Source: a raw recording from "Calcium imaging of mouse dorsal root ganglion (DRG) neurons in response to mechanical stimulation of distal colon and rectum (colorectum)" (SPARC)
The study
The authors image whole dorsal root ganglia (DRG), ex vivo and still connected to the colorectum, while stimulating it mechanically or chemically, to characterise colorectal afferents and locate them among ganglia.

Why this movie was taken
One of many routine recordings, not chosen for its content. T12 DRG, female mouse, 18.5 weeks, zymosan group. Stimulus, read from the file name: fluid flow along the colorectal lining (mucosal shear; 20-30 ml/min in the record); onset not recorded. VGLUT2 sensory neurons express GCaMP6f (brighter when calcium rises); only a small share of a ganglion's neurons serve the colon. Widefield. Top: fluorescence as deposited, reduced in size. Bottom: same field, aligned, each spot's rise over baseline relative to its surroundings (black none, white 4%), lightly smoothed; it hides field-wide changes, and focus shifts, movement or debris can light it up; rings or crescents during shifts are probably dust. 174 frames, one in 11 of 1909 kept, so brief events can be missed. No time stamps (complete recordings last about 30-35 s); scale not recorded.

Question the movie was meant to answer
Do any neurons in this ganglion change calcium during mucosal shear, and if so which, when and for how long?

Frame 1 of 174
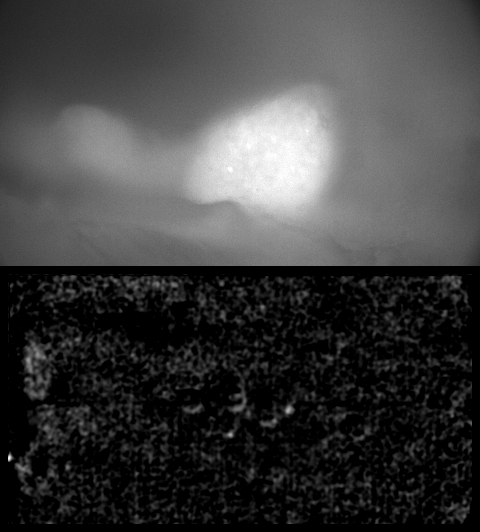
The bright body is the T12 dorsal root ganglion, a packed cluster of sensory neuron somata. A dimmer, out-of-focus lobe beside it is joined by a tissue bridge, probably nerve or root. Each neuron sends one axon branch to a peripheral target and another to the spinal cord, and a few of those here should end in the colorectum. When flow shears the lining, mechanically sensitive endings may depolarise, directly or through signals from the epithelium. Spikes that reach the ganglion and invade the soma open voltage-gated calcium channels, and GCaMP6f brightens within a fraction of a second, then fades more slowly. Zymosan, used elsewhere to inflame the colon and sensitise afferents, could lower their thresholds, but one ganglion cannot test that.

The VGLUT2 neurons now show strong resting GCaMP6f fluorescence that blurs together through the ganglion's depth, with only a few somata standing out. That brightness reflects expression and cell density as well as calcium, so it does not mark active cells. Two compact spots rise slightly above baseline within the ganglion, one over its brightest soma. They could be calcium, but nearby crescents suggest a small shift, which can also light up a bright cell's edge. No neuron can yet be called responsive, and whether flow has begun is unknown.

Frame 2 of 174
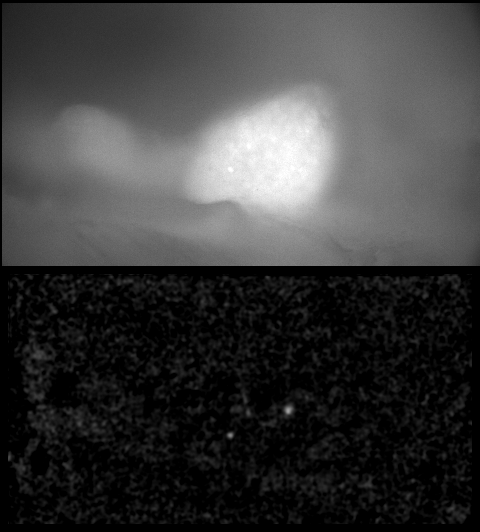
Two sites in the ganglion keep their fluorescence above baseline while the crescents around them largely fade, which strengthens the case that at least one is a neuron with raised calcium. The better candidate, deeper into the ganglion from the brightest soma, is now a rounded spot of plausible soma size and only slightly weaker than before. Calcium filling a cell body would look like this, whereas a shifted edge would more likely leave a crescent. The spot over the brightest soma is smaller and loses about a fifth of its signal in this one step. It remains ambiguous, because even a slight misalignment or focus change can alter such a bright, compact source.

Only about 0.2 s separates these frames, well within the time GCaMP6f and somatic calcium take to decay, so persistence does not require continued firing. Both sites were already raised at the start, so their onset was not captured. They could reflect spontaneous spikes, activity from before the recording or flow already under way. Most of the ganglion shows no distinct change.

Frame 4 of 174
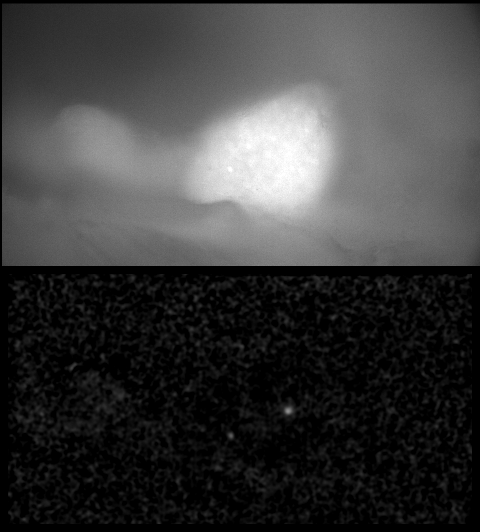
The two candidate sites in the ganglion still hold fluorescence above baseline, but both are slightly dimmer over these roughly 0.4 s, and no other neuron has clearly joined them. The better candidate remains a compact, soma-sized spot that stays in place even now that the crescents around it are gone. That favours a real calcium rise in one cell over a shifted edge. The spot over the brightest soma is fainter and still uncertain.

If both are neurons, the slow dimming probably reflects pumps and exchangers clearing calcium, and calcium leaving GCaMP6f, after spikes that preceded the recording. A lone brief burst should fade close to baseline within a second or two, whereas continued firing would hold or renew the signal. Two cells declining together could also mean the tissue is settling back into focus, so the decline is not yet evidence of a response ending. Nothing here looks like an onset that could be tied to flow.

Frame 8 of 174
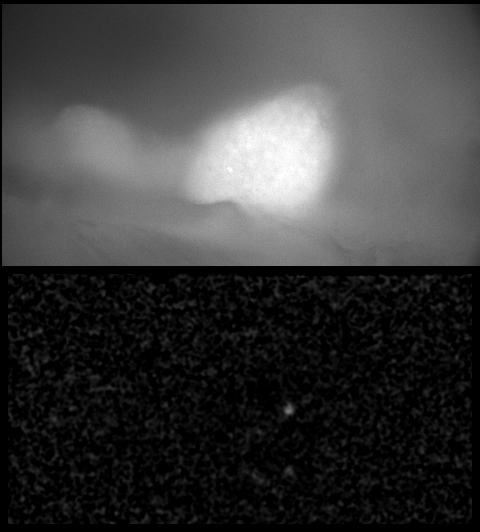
The two candidate sites now part ways: the deeper one keeps most of its signal, while the spot over the brightest soma sinks into the background over these roughly 0.7 s. The faint, diffuse rise over the neighbouring lobe fades over the same period. Tissue settling or refocusing could explain both losses, so the brightest soma is now the weaker candidate, although calcium clearance after a small burst would also fit.

The deeper candidate stays compact and in place, somewhat dimmer and less sharply peaked. Its persistence while the other signals disappear makes a shared settling artefact less likely and a neuron with raised calcium more likely. After more than a second, either it is still firing at a low rate or its soma is clearing a larger calcium load slowly; the frames cannot separate these.

Two weak patches have appeared along the ganglion's lower margin. One is crescent-like, which at a tissue edge suggests movement. The other roughly doubles its signal at one fixed place, so it could be a neuron beginning to fire, although its outline is still irregular.

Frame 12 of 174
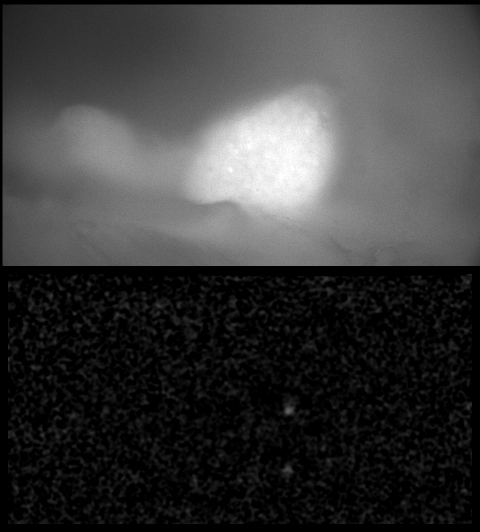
The deeper candidate neuron still holds its signal about 2 s into the recording, slightly dimmer than about 0.7 s ago. That is long for one brief burst reported by GCaMP6f, so low-rate firing or slow clearance of a large calcium load is now more likely, although a slow focus drift over this cell could also keep it above baseline. A faint shoulder has appeared on one side of it, perhaps a neighbouring soma, scattered light or a slight displacement.

The two patches at the ganglion's lower margin have separated: one fades into the background, while the other stays in place, becomes more compact and peaks just before 2 s. A rise of about a second at a fixed, soma-sized spot makes it a weak candidate neuron, though the tissue edge still makes displacement plausible. The brightest soma and neighbouring lobe show no distinct rise. With no sharp onset and no marked start of flow, neither signal can be tied to shear.

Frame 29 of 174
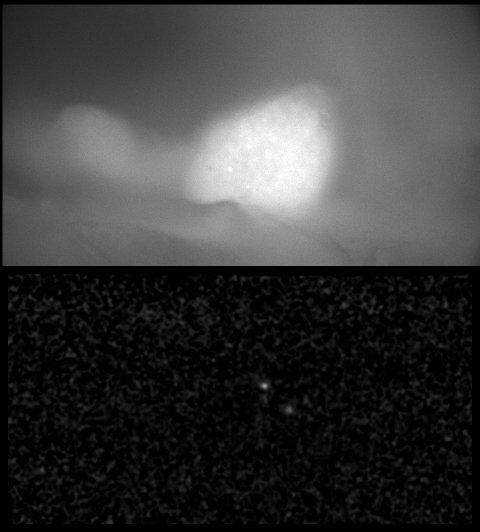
A new candidate neuron has raised its calcium closer to the ganglion's upper flank: its signal was barely detectable about a second ago and has since climbed to a compact peak brighter than the deeper candidate. This is the clearest onset captured so far. A rise spread over about a second suggests calcium building up over repeated spikes rather than one spike, whose GCaMP6f rise would be much faster.

Just before it, a site between one and two soma-widths away brightened and then faded within about a second. Both were briefly visible together at fixed places, which favours two neighbouring cells, although local displacement could also pass a signal between adjacent spots.

The deeper candidate remains raised but dimmer after about 5 s, so slow calcium clearance or waning, low-rate firing still fits. The lower-margin candidate has faded, leaving displacement or a small transient unresolved. The new onset could reflect shear or spontaneous activity, since the start of flow is unknown.

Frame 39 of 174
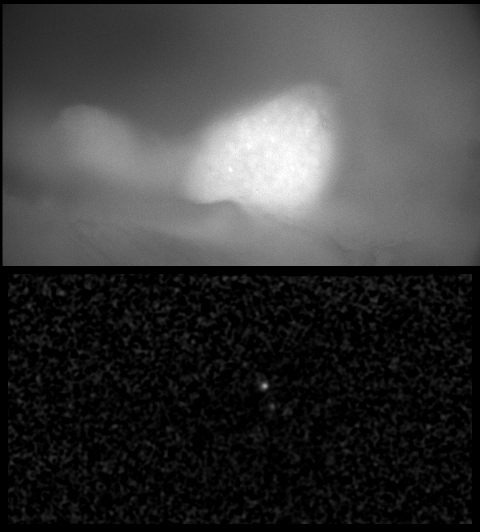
The upper-flank neuron is holding its calcium high: its compact signal has stayed in place, at about the same strength, for most of the roughly 2 s since the last note. A single spike's GCaMP6f signal would largely have decayed by now, so repeated firing is probably holding calcium influx near the rate of clearance. The fixed position also makes a passing particle unlikely here.

The deeper candidate, by contrast, loses about two-fifths of its signal within half a second early in this interval, then sags to about a quarter of its starting level. If it is a neuron, its firing has probably slowed or stopped and its remaining calcium is being cleared.

The cell beside the upper neuron flashes again at about 5.5 s, in exactly the place where it flashed about 1.5 s earlier. It rises within about half a second and fades nearly as fast, so two short bursts in one neuron fit better than drifting debris. As it fades, another site nearer the deeper candidate rises within half a second and then slowly weakens, perhaps a small burst in a further cell. The staggered timing shows no shared onset that would point to flow starting.

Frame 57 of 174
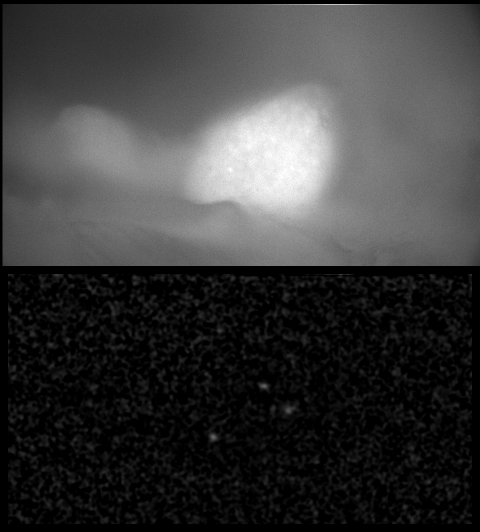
Two sites in the ganglion raise their fluorescence almost together, about 9 s into the recording, as the upper-flank neuron begins to lose its signal. One, a new compact candidate near the end facing the neighbouring lobe, goes from background to a clear soma-sized spot within about half a second, strengthens and then dims slightly, as after a short burst of spikes. The other is the deeper candidate itself. Its signal had sunk to about a sixth of its starting level, then doubles within about half a second at the same place and holds, so that cell has probably begun firing again.

The upper-flank neuron held its calcium for over 3 s and has since fallen by about two-fifths, most of it within about 1 s, probably because its firing slowed and clearance exceeded influx. Its neighbour flashes for a third time, at about 8 s and again for less than a second. Three similar transients at one fixed place fit intermittent short bursts, or even single spikes, in one neuron.

Near-simultaneous onsets in separated cells could reflect a common drive such as shear, or coincidence. A focus shift is a poor explanation, because the ganglion's own texture stays equally sharp. Flow onset remains unknown.

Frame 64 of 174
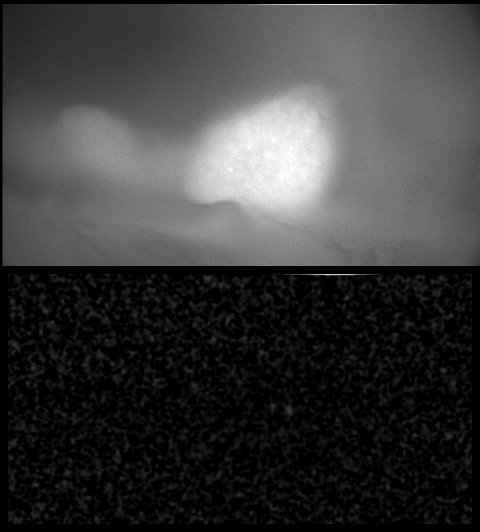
The ganglion's active sites are returning toward rest, each on its own schedule, over these roughly 1.3 s. The candidate neuron near the end facing the neighbouring lobe loses its signal steadily and is close to background by about 12 s. Its rise within about a second and decline over about two fit a short burst of spikes, followed by calcium clearance and release from GCaMP6f; in a similar mouse ganglion preparation, GCaMP6f usually returned to baseline within 1-2 s (PMC6513768).

The upper-flank neuron fades over the same period, ending a signal of about 7 s, so its firing has probably stopped. The deeper candidate outlasts both, staying compact before it dims to a weak remnant, which suggests later spikes or a larger calcium load. A faint spot next to it, where a small burst was seen several seconds earlier, barely exceeds background.

This staggered loss argues against one uniform focus shift, though local tissue movement remains possible. No new neuron is clearly recruited, and with flow timing unknown, this quieting cannot be called adaptation to shear or its end.

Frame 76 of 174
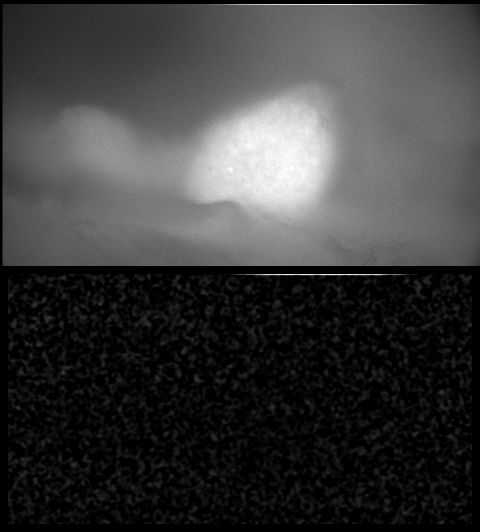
The neuron near the end of the ganglion facing the neighbouring lobe fires again briefly. The signal rises at the same place as the flash about 3 s earlier, a short distance from the brightest soma. It goes from barely detectable to its peak within about half a second, then falls to less than half over roughly a second while staying in place. Fast entry, slower clearance and repetition at one spot fit short bursts in a single neuron better than a drifting particle.

The remnant at the deeper candidate's site is weak and still dwindling, so its calcium is probably close to rest. The faint spot beside it flickers twice at about 13-14 s, at the place where it rose before, which strengthens it as a separate cell.

By about 14 s only faint traces remain. Brief, repeated activity at scattered sites fits sporadic spontaneous firing; with flow timing unknown, a weak response to shear remains possible.

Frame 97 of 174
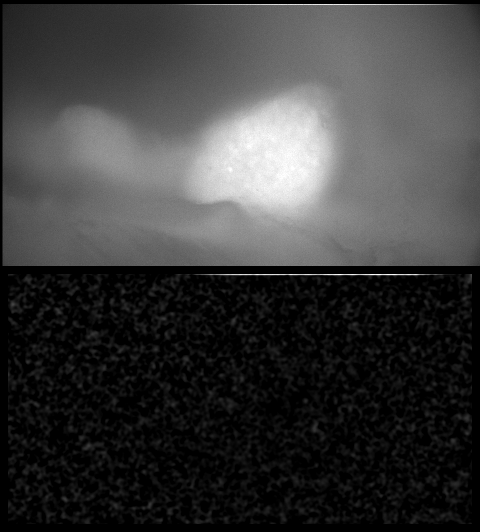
The ganglion is nearly quiet for roughly 4 s, to about 18 s, with no VGLUT2 neuron showing a strong or lasting calcium rise. The cell near the end facing the neighbouring lobe rises once more at about 16 s, weakly and for less than a second, so it may have fired a spike or two. A faint patch toward the side of the ganglion away from the neighbouring lobe has roughly doubled over the interval. It creeps upward without an onset, which fits slow displacement or uneven bleaching better than a burst of spikes.

The other cells have probably stopped firing and cleared their calcium to rest. Sustained firing like that inferred for the upper-flank neuron should still be detectable here, but isolated spikes, deep neurons or a rise shared across the ganglion could be missed.

If shear is under way, it is not holding any resolved neuron in strong, continuous discharge. Adapting afferents might have fallen silent, flow might not have started, or few T12 neurons may supply the sheared region; in mouse tracing, only a few scattered T10-12 neurons reach the distal colon (PMC11263295). The frames cannot separate these.

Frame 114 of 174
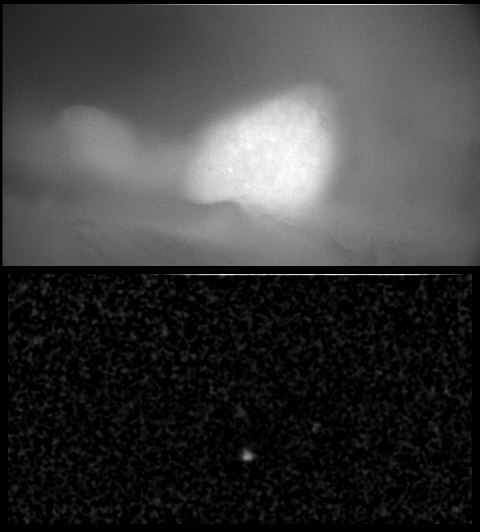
A VGLUT2 neuron near the ganglion's lower margin, beside the notch and a short distance from the brightest soma, raises its calcium and ends the quiet period. Its site is at background shortly before 18 s, becomes a clear soma-sized spot over roughly a second, then holds for roughly 2 s without drifting. Fast entry followed by a plateau fits a burst that continues as repeated firing, because GCaMP6f should have faded visibly after one brief burst. Movement is an unlikely cause: the spot is fixed, has no paired crescent, and the ganglion's texture neither shifts nor blurs as it rises. It is not the earlier lower-margin candidate, which lay about five soma-widths away.

The faint patch away from the neighbouring lobe keeps its slow rise at one place, still without an onset, so it remains an insecure candidate. Another faint patch appears late, deeper in the ganglion, and is also insecure.

Sustained discharge in one cell could be a shear response or spontaneous firing; without flow timing, the frames cannot decide.

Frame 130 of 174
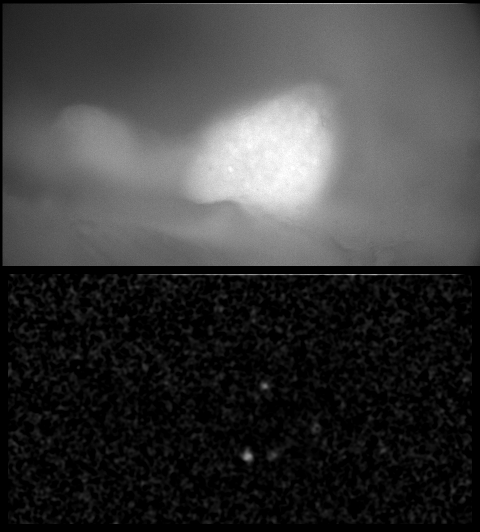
The upper-flank neuron fires again and joins the lower-margin cell. Its site, unchanged in place, leaves background about a second into this roughly 3 s interval, after some 10 s near rest. Its signal climbs within about a second, then more slowly, to about two-thirds of its first peak and holds there, which fits renewed but weaker repeated firing.

The lower-margin neuron keeps its calcium high at nearly constant strength, now for about 5 s. Spikes are probably still arriving often enough for influx to balance clearance; the tissue shows almost no loss of sharpness, so a focus change is a weaker explanation for the plateau. A fainter, less compact patch appears beside it in the last second or so and is not yet a secure cell.

The weak candidate away from the neighbouring lobe now looks like a ring. With its slow, stepless rise, this makes dust or drift more likely than a firing neuron. The deeper patch has faded.

Staggered, sustained activity in a few cells would suit a slowly recruited shear response, but a neuron that had already fired and fallen silent earlier could equally be discharging spontaneously.

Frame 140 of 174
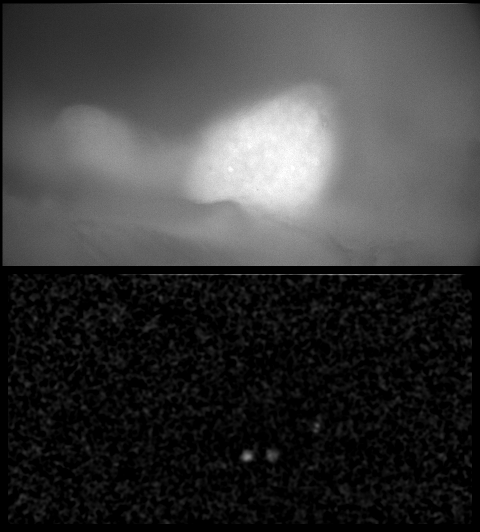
A second neuron near the lower margin now appears to be firing alongside the first. The fainter patch beside the lower-margin cell strengthens over about a second into a rounded, soma-sized spot, then holds or dims slightly. A dark gap separates the two, so scattered light from the first cell is an unlikely source. This slow climb fits calcium accumulating over repeated spikes.

The first lower-margin neuron keeps its calcium high, now for about 7 s, so its discharge has probably continued. The upper-flank neuron does the opposite: it loses about half its signal within a second and is close to background by about 26 s, as expected if its firing stopped and calcium was cleared.

The ring away from the neighbouring lobe looks broken into specks, but its overall strength is unchanged, so its nature is no clearer. Neighbouring cells active together could share an input, but their staggered onsets do not establish shear as the cause.

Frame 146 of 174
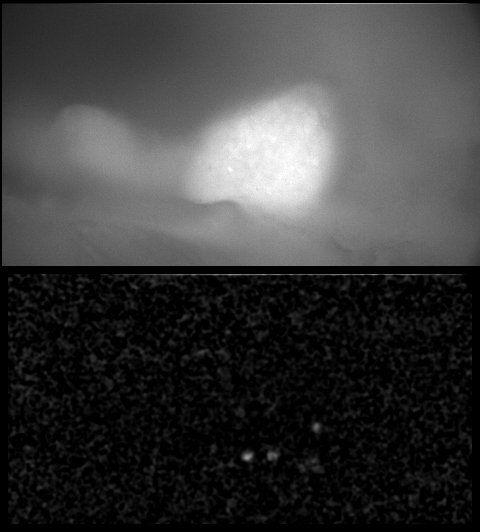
The two lower-margin neurons keep their calcium raised together for about another second, to roughly 27 s. The first has now been high for about 8 s with little loss, and its neighbour climbs a little further. Repeated spikes are probably still replacing the calcium that each cell clears.

The site away from the neighbouring lobe changes most: after its long, slow climb it strengthens by about half within half a second and becomes one compact spot that stays in place. A neuron starting to fire could look like this, but its earlier ring shape and stepless rise keep it uncertain. A broad, irregular patch appears nearby toward the ganglion's edge, wider and flatter than the other spots, as an out-of-focus cell or a local movement would be. Deeper in the ganglion another weak patch returns at about 26 s. These are too faint or diffuse to count as evidence of recruitment by shear.

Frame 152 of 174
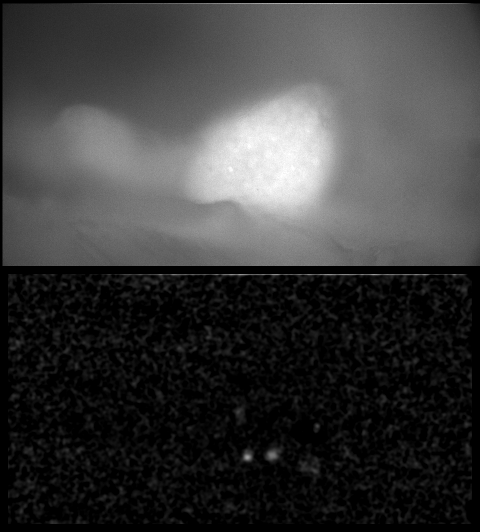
The second lower-margin neuron gains on its neighbour: over about a second its calcium signal becomes stronger, rounder and broader, and now nearly matches the first cell's. A renewed climb after a plateau suggests faster firing, adding calcium more quickly than the soma clears it. The first cell stays high, about 9 s after its onset, so its discharge has probably continued.

The site away from the neighbouring lobe loses about half its signal at the very end of the interval, but this is probably not a calcium change. A small dark patch has crossed the ganglion toward it over the preceding half second and now overlaps it, as drifting debris would, so the site is being shaded. A bright patch passed briefly outside the ganglion just before.

Deeper in the ganglion, an elongated patch strengthens weakly, too irregular to call a neuron with confidence. The broad edge patch persists, still without a soma's outline. Shear remains unproven as the driver.

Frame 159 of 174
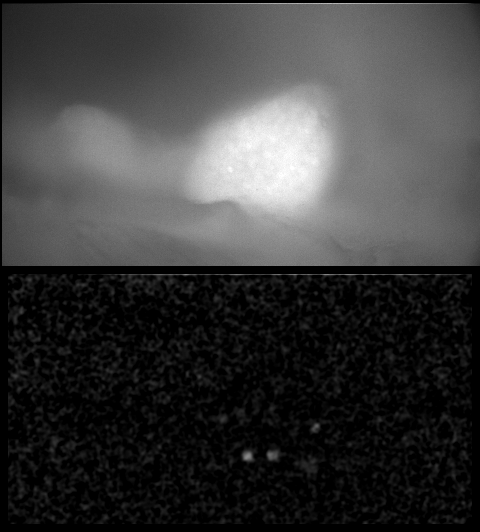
The two lower-margin neurons still hold their calcium well above baseline over this roughly 1.3 s, the first now for about 10 s and its neighbour for several. Spikes are probably still arriving in both, but the second cell's climb has stopped and its signal is slightly weaker, so its firing may have levelled off or slowed.

The site away from the neighbouring lobe brightens again within about half a second, then dims a little. Its recovery as the dark zone clears supports passing debris having shaded it, so the earlier fade need not mean firing stopped; its uneven shape still leaves dust or a neuron possible.

The deeper elongated patch weakens without quite vanishing, and the edge patch weakens too. A faint spot appears late toward the upper flank, too weak to call a neuron. Nothing marks flow starting or stopping.

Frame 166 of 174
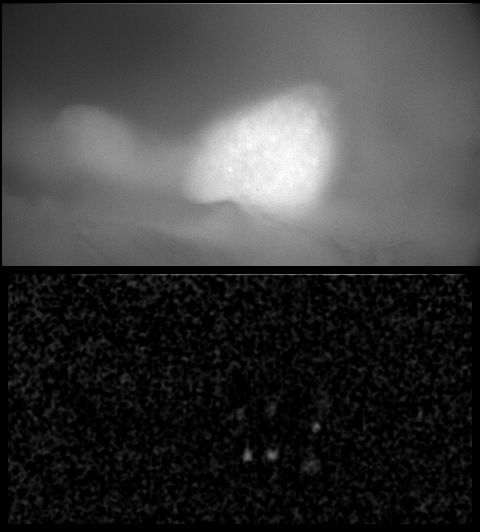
The two lower-margin neurons begin to differ by about 31 s. The first, nearer the brightest soma and now raised for more than 11 s, loses roughly a quarter of its calcium signal over this interval, so its firing has probably started to slow. The second stays nearly steady, so spikes are probably still replacing its cleared calcium. One cell fading while its close neighbour holds is poorly explained by a shared drift or focus change.

The site away from the neighbouring lobe holds its signal for the whole 1.3 s and looks a little more compact, which alone does not separate a neuron from dust. The edge patch strengthens again beside it, but is broader than the other spots and diffuse, as out-of-focus cells or moving tissue would be.

Deeper in the ganglion and toward the upper flank, two weak patches strengthen and persist. One lies where the elongated patch was; the other is at the site beside the deeper candidate that flickered repeatedly earlier. They are probably weakly active or deep neurons, the second more securely because it has been active at the same place before, but they do not establish recruitment by shear.

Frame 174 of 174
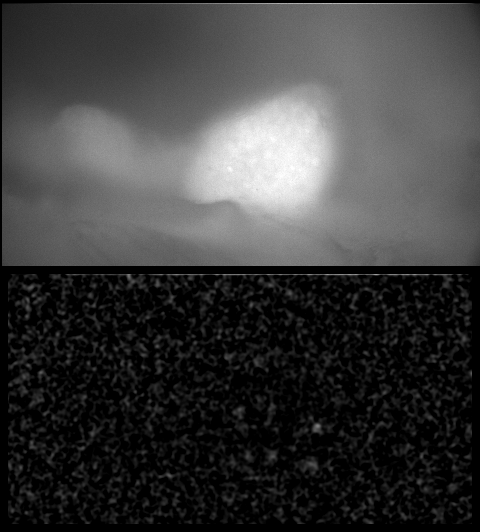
The two lower-margin neurons lose calcium together over the last 1.5 s, ending plateaus of roughly 12 s in the first and about 8 s in its neighbour. The first, nearer the brightest soma, was already dimming and falls to about a third of its peak, while the second holds briefly before it falls to little more than half. Neither has reached baseline when the recording stops. Firing has probably slowed or stopped in each, letting clearance outpace influx. The staggered decline fits two separate neurons better than one shared focus change, although the grain is stronger across the whole last frame and makes both look fainter.

The site away from the neighbouring lobe keeps its signal, so a general settling of the tissue is a poor explanation, but its slow rise and ring-like history still leave dust or drift possible. The edge patch strengthens, and the two weak patches deeper and toward the upper flank both persist.

Across the recording, a few scattered sites changed calcium for about one to twelve seconds, the lower-margin pair and the twice-active upper-flank neuron most persuasively. Without flow timing, shear responses and spontaneous firing cannot be separated.

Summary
T12 sensory neurons carry signals from peripheral endings toward the spinal cord. When spikes reach the soma, calcium enters through voltage-gated channels and brightens GCaMP6f; clearance then dims it. Only a few scattered sites in this ganglion did this visibly, at times estimated from frame number. A deeper candidate was already raised at the start, sank to about a sixth by 8 s, then rose again at about 9 s. An upper-flank neuron rose at about 4-5 s, held for over 3 s, decayed by about 12 s, and was active again at about 22-25 s. A close neighbour flashed three times, at about 4, 5.5 and 8 s. A cell facing the neighbouring lobe flashed at about 10 and 13 s. The ganglion was then nearly quiet until about 18 s. A lower-margin neuron held its calcium high for roughly 12 s. A second became visible near 23 s and climbed until about 28 s; both were falling, but not at baseline, at the end. The plateaus probably reflect repeated firing; the tissue moved and blurred too little to explain them easily.

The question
The movie answers this partly. Some neurons very probably changed calcium, but the movie cannot show that shear caused it, because flow onset is unknown and there is no marked period without flow. The strongest cases are the lower-margin pair (first cell from about frame 100, second from about 124, both raised at 146 and fallen to about a third and a half of peak at 174) and the upper-flank neuron (raised at 29, lost by 64, raised again at 130). They lasted about 12, at least 8, and 7 then 3 s. Frame 76 shows only faint traces. The site away from the neighbouring lobe, raised at 146 and 174, climbed slowly from about 11 s with no onset and could be dust or drift. Five other recordings of this ganglion argue against a fixed set of shear-driven cells: each shows its own scattered, staggered sites, during shear and distension alike. The upper-flank site was active in one of three other shear recordings, and the first lower-margin site in none, although focal depth may differ in some. Deep, very brief or ganglion-wide responses could be missed.

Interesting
1. Some cells brightened for about a second, repeatedly, and others for many seconds. They could be different afferent classes, or the same class driven differently. I am fairly sure the durations differ, but not why. Repeated timed flow, with intracellular recording from the same somata, would test this.

2. The two lower-margin neurons started about 4-5 s apart, then stayed active together. They could share a receptive field or influence each other; in mice, colonic inflammation increases gap-junction coupling among glia around DRG neurons, and between a minority of the neurons themselves (PMC4602093). Their overlap is secure, but coupling is speculative: in a distension recording the second cell's site was strongly active while the first's stayed silent. Mapping their receptive fields, then blocking gap junctions, would separate these.

3. Several sites seen here, including the deeper one and the upper neuron's flashing neighbour, were active again in other shear and distension recordings. That supports real neurons over debris, and fits spontaneous discharge or afferents sensitive to both stimuli; confidence in either is low. Volumetric imaging with a logged flow onset and repeated no-flow trials would test it.

